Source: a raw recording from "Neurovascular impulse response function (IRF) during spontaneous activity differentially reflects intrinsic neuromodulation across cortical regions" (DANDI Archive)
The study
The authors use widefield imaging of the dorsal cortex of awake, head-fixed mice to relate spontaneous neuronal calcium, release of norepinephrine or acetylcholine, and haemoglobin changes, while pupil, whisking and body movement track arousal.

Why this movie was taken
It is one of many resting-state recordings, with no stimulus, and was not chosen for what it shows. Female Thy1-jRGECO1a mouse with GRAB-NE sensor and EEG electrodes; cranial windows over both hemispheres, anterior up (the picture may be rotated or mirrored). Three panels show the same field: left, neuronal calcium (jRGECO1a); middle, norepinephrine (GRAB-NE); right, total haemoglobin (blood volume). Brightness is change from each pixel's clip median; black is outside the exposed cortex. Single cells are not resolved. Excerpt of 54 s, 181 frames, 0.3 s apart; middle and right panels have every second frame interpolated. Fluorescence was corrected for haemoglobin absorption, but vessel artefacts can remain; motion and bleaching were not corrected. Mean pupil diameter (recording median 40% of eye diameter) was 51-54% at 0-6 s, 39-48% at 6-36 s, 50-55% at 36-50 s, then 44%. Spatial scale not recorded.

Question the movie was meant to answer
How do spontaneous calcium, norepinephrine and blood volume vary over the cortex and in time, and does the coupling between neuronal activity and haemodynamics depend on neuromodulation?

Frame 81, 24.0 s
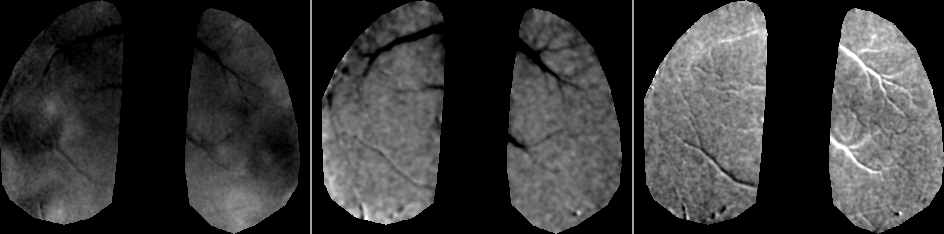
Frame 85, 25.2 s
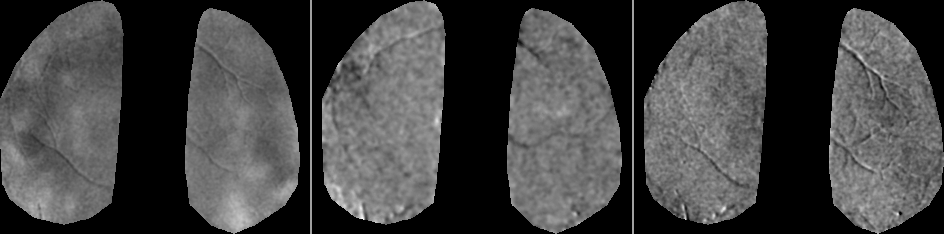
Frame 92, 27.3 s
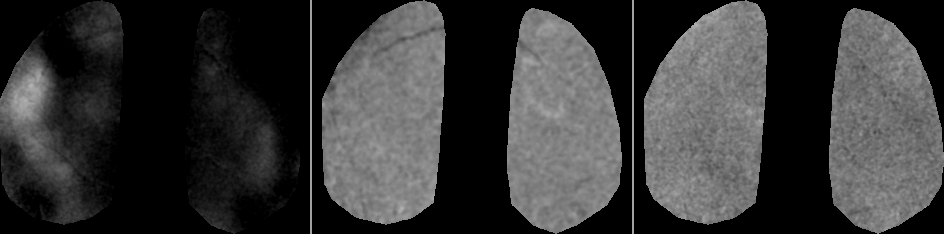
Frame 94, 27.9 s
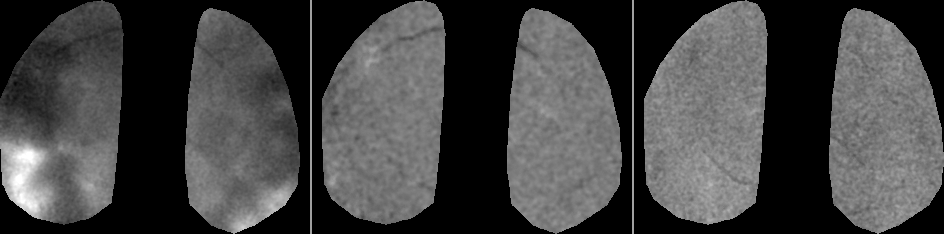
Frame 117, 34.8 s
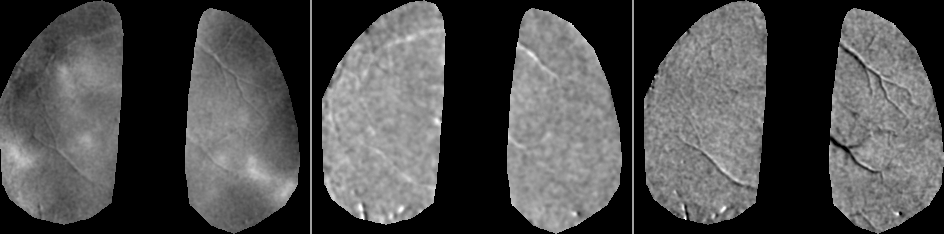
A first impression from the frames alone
Sub-second, nearly cortex-wide calcium collapse with an arc of spared firing, then a switch to posterior-lateral cortex. Seen: at 27.3 s calcium is at its deepest over almost the whole field while one lateral arc fires. By 27.6 s the arc has gone and medial cortex has recovered, and at 27.9 s posterior-lateral cortex bursts. GRAB-NE and blood volume show nothing comparable, although both are interpolated at 27.3 s and could miss a brief event. Known: K-complex-like or slow-wave down states silence wide areas while the pupil is small, and jRGECO1a decays over hundreds of milliseconds. Inference: this may be a down-state event in a drowsy mouse with one region escaping. The fall is fast for the indicator, so substantial tonic firing, or an illumination dip in that channel alone, must also be considered.

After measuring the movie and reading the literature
Brief cortex-wide calcium trough sparing one lateral strip
For about a third of a second calcium was low over nearly all the visible cortex of one resting mouse except one strip, and posterior-lateral cortex then lit up; it was seen once in five recordings, and chance overlap of common patterns is the likeliest reading, not a proven one.

The claim needs three tests that cannot be run here: EEG at 27 s, raw red-channel intensity, and the unseen 10 Hz frames. The cause is therefore untested, and the full pattern was seen once, in one of five calcium movies.

What is seen: at 27.3 s mean calcium reaches its clip minimum, -2.98% dF/F, with 88% of pixels below -1.5%. A strip in the picture-left hemisphere, 9% of the field, stays near +0.5%. One frame later the strip is at -3.0% and medial cortex has largely recovered; at 27.9 s posterior-lateral cortex is bright on both sides (+4.9%, +2.9%). The display floor hides the true depth.

Two parts of the description change. The mean had been sliding for 0.9 s before the last step, so this is not a sub-second collapse. The strip's level is ordinary for that region; it failed to fall.

Ordinary fluctuation fits most of it. Surrogates reach this depth in 8.8% of runs. The same mouse shows a similar one-frame trough in another recording, and the lateral and posterior-lateral maps both recur within the clip at r=0.85. No rebound followed troughs above chance in four movies.

Several measurements go the other way. This frame has the most extreme robust z and the largest low area in pixel SD of the five movies. Nineteen frames have at least 70% of the field low; five contain a spared patch, but of the six frames at 80%, only this one does. The other mice never reach 80%, and one of the two same-mouse movies that do has darkened vessels. Removing the global mean weakens my low-rank argument.

Processing could have contributed. Every third calcium frame is kept, so order and speed may be aliased; norepinephrine and blood-volume frames at that instant are interpolated; the floor clips 17.6% of pixels. A uniform lamp dip cannot explain the maps, but a small one on top of real activity can: the right hemisphere's dip is unusually uniform (98th percentile), though clipping exaggerates that.

Drowsiness is not supported: pupil near its recording median, whisking and movement above theirs. Down states and local or global slow waves in quiet waking are known; the nearest paper I opened is PMC5401891. Only the single coincidence is new. Estimates: 65% ordinary fluctuation, 18% distinct OFF period, 12% small lamp dip plus activity, 5% other. The abstract mentions no such event; the paper was not found. Interest is low.

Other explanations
1. A distinct brief OFF/down state with local escape (about 18%).
For: bilateral, widespread, brief, followed by a bilateral burst; down states occur in awake quiet mice.
Against drowsiness: pupil 39% at 26-28 s is near its recording median of 40, although it is the clip's minimum, while whisking (0.09 against 0.05) and movement (1.6 against 1.1) are above their medians. The untested EEG is decisive. The boundary with the best explanation is not sharp: an ordinary trough may be a mild down state.

2. A small illumination or exposure dip added to real activity (about 12%).
For: left medial and right cortex moved by similar amounts (-2.0, -2.4, then +2.2, +2.1); the right hemisphere's one-frame dip is unusually uniform (mean -2.24, SD 0.84, 98th percentile of |mean|/SD); NE and HbT are interpolated at that instant.
Against: 26% of right pixels are on the display floor, which itself reduces the measured SD; unclipped pixels have a typical step SD (0.86 against 0.92); the left hemisphere is not uniform (59th percentile); frames 91 and 93 are also low. A pure uniform step as the whole event is excluded.

3. Haemodynamic, vessel or motion artefact (about 3%).
Against: vessel contrast in calcium is ordinary at 91-94 (z -0.5 to -0.9). Not tested at the frame itself, because HbT is interpolated.

4. Aliasing of faster (2-5 Hz) activity (about 2% as sole cause, likely contributor): two of three source frames are unseen, so the order of the 'switch' is uncertain.

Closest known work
Nearest opened: PMC5401891 (passages). Voltage imaging over one or two hemispheres; wave events recruiting at least 50% of cortex fall into a few conserved motifs, and it states that slow waves alternating with silence occur in resting wakefulness and can be local or global. Same: widespread events, recurring motifs. Differs: barbiturate to awakening, depolarising waves, voltage. Left as new: only the single coincidence of a near-global calcium trough with one spared lateral strip and a posterior-lateral burst, seen once.

Others:
- PMC10015011 (opened in passages): awake voltage imaging, local wave patterns with fewer large waves, transient sleepiness. Differs: voltage phase patterns.
- PMC9722264 (opened in passages): persistent versus slow-wave states with silent periods in widefield calcium and LFP; slow-wave state mainly under isoflurane.
- PMC5444901 (opened in passages): up/down transitions in awake quiet mice; single-cell electrophysiology.
- PMC6181368 (opened in passages): Thy1-jRGECO1a half-decay 110-180 ms.
- PMC11177117 (opened in passages): closely related instrument and mouse line (GP8.20).
- PMC4686423 (search opening only, a check, not opened): locally induced slow waves.

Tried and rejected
- Uniform illumination step as the whole explanation: rejected by spatial difference maps, but a small added dip is not rejected; the right hemisphere's dip is in the 98th percentile for uniformity.
- Trough followed by posterior-lateral rebound as a rule: p = 0.56, 0.99, 0.47, 0.99. Relative to the global mean it was p = 0.077 in this clip and not low elsewhere (0.86, 0.27, 0.96).
- Spared arc as a rule: arc minus global at troughs not above chance in four movies (P 0.62-1.00); in this clip +3.5 at frame 92, negative at the other five troughs. In Thy1_335 the arc region rose after troughs (p = 0.039, uncorrected for many tests).
- Trough depth as an outlier: surrogate P = 0.088, marginal.
- My earlier claim that troughs in 4 of 4 other movies are comparable: narrowed. At 80% of area it is 2 of 2 same-mouse and 0 of 2 other mice, and one of those has vessel darkening.
- My earlier 92% low-rank argument: weakened to 66% against 50% once the global mean is removed.
- HbT echo of the burst: clip-wide coupling is measurable (arc r=0.49 at 0.6 s), but no clear single-event response.
- Map recurrence is partly commonness: a typical left frame's best match is r=0.68. Cross-movie alignment was by bounding box only.

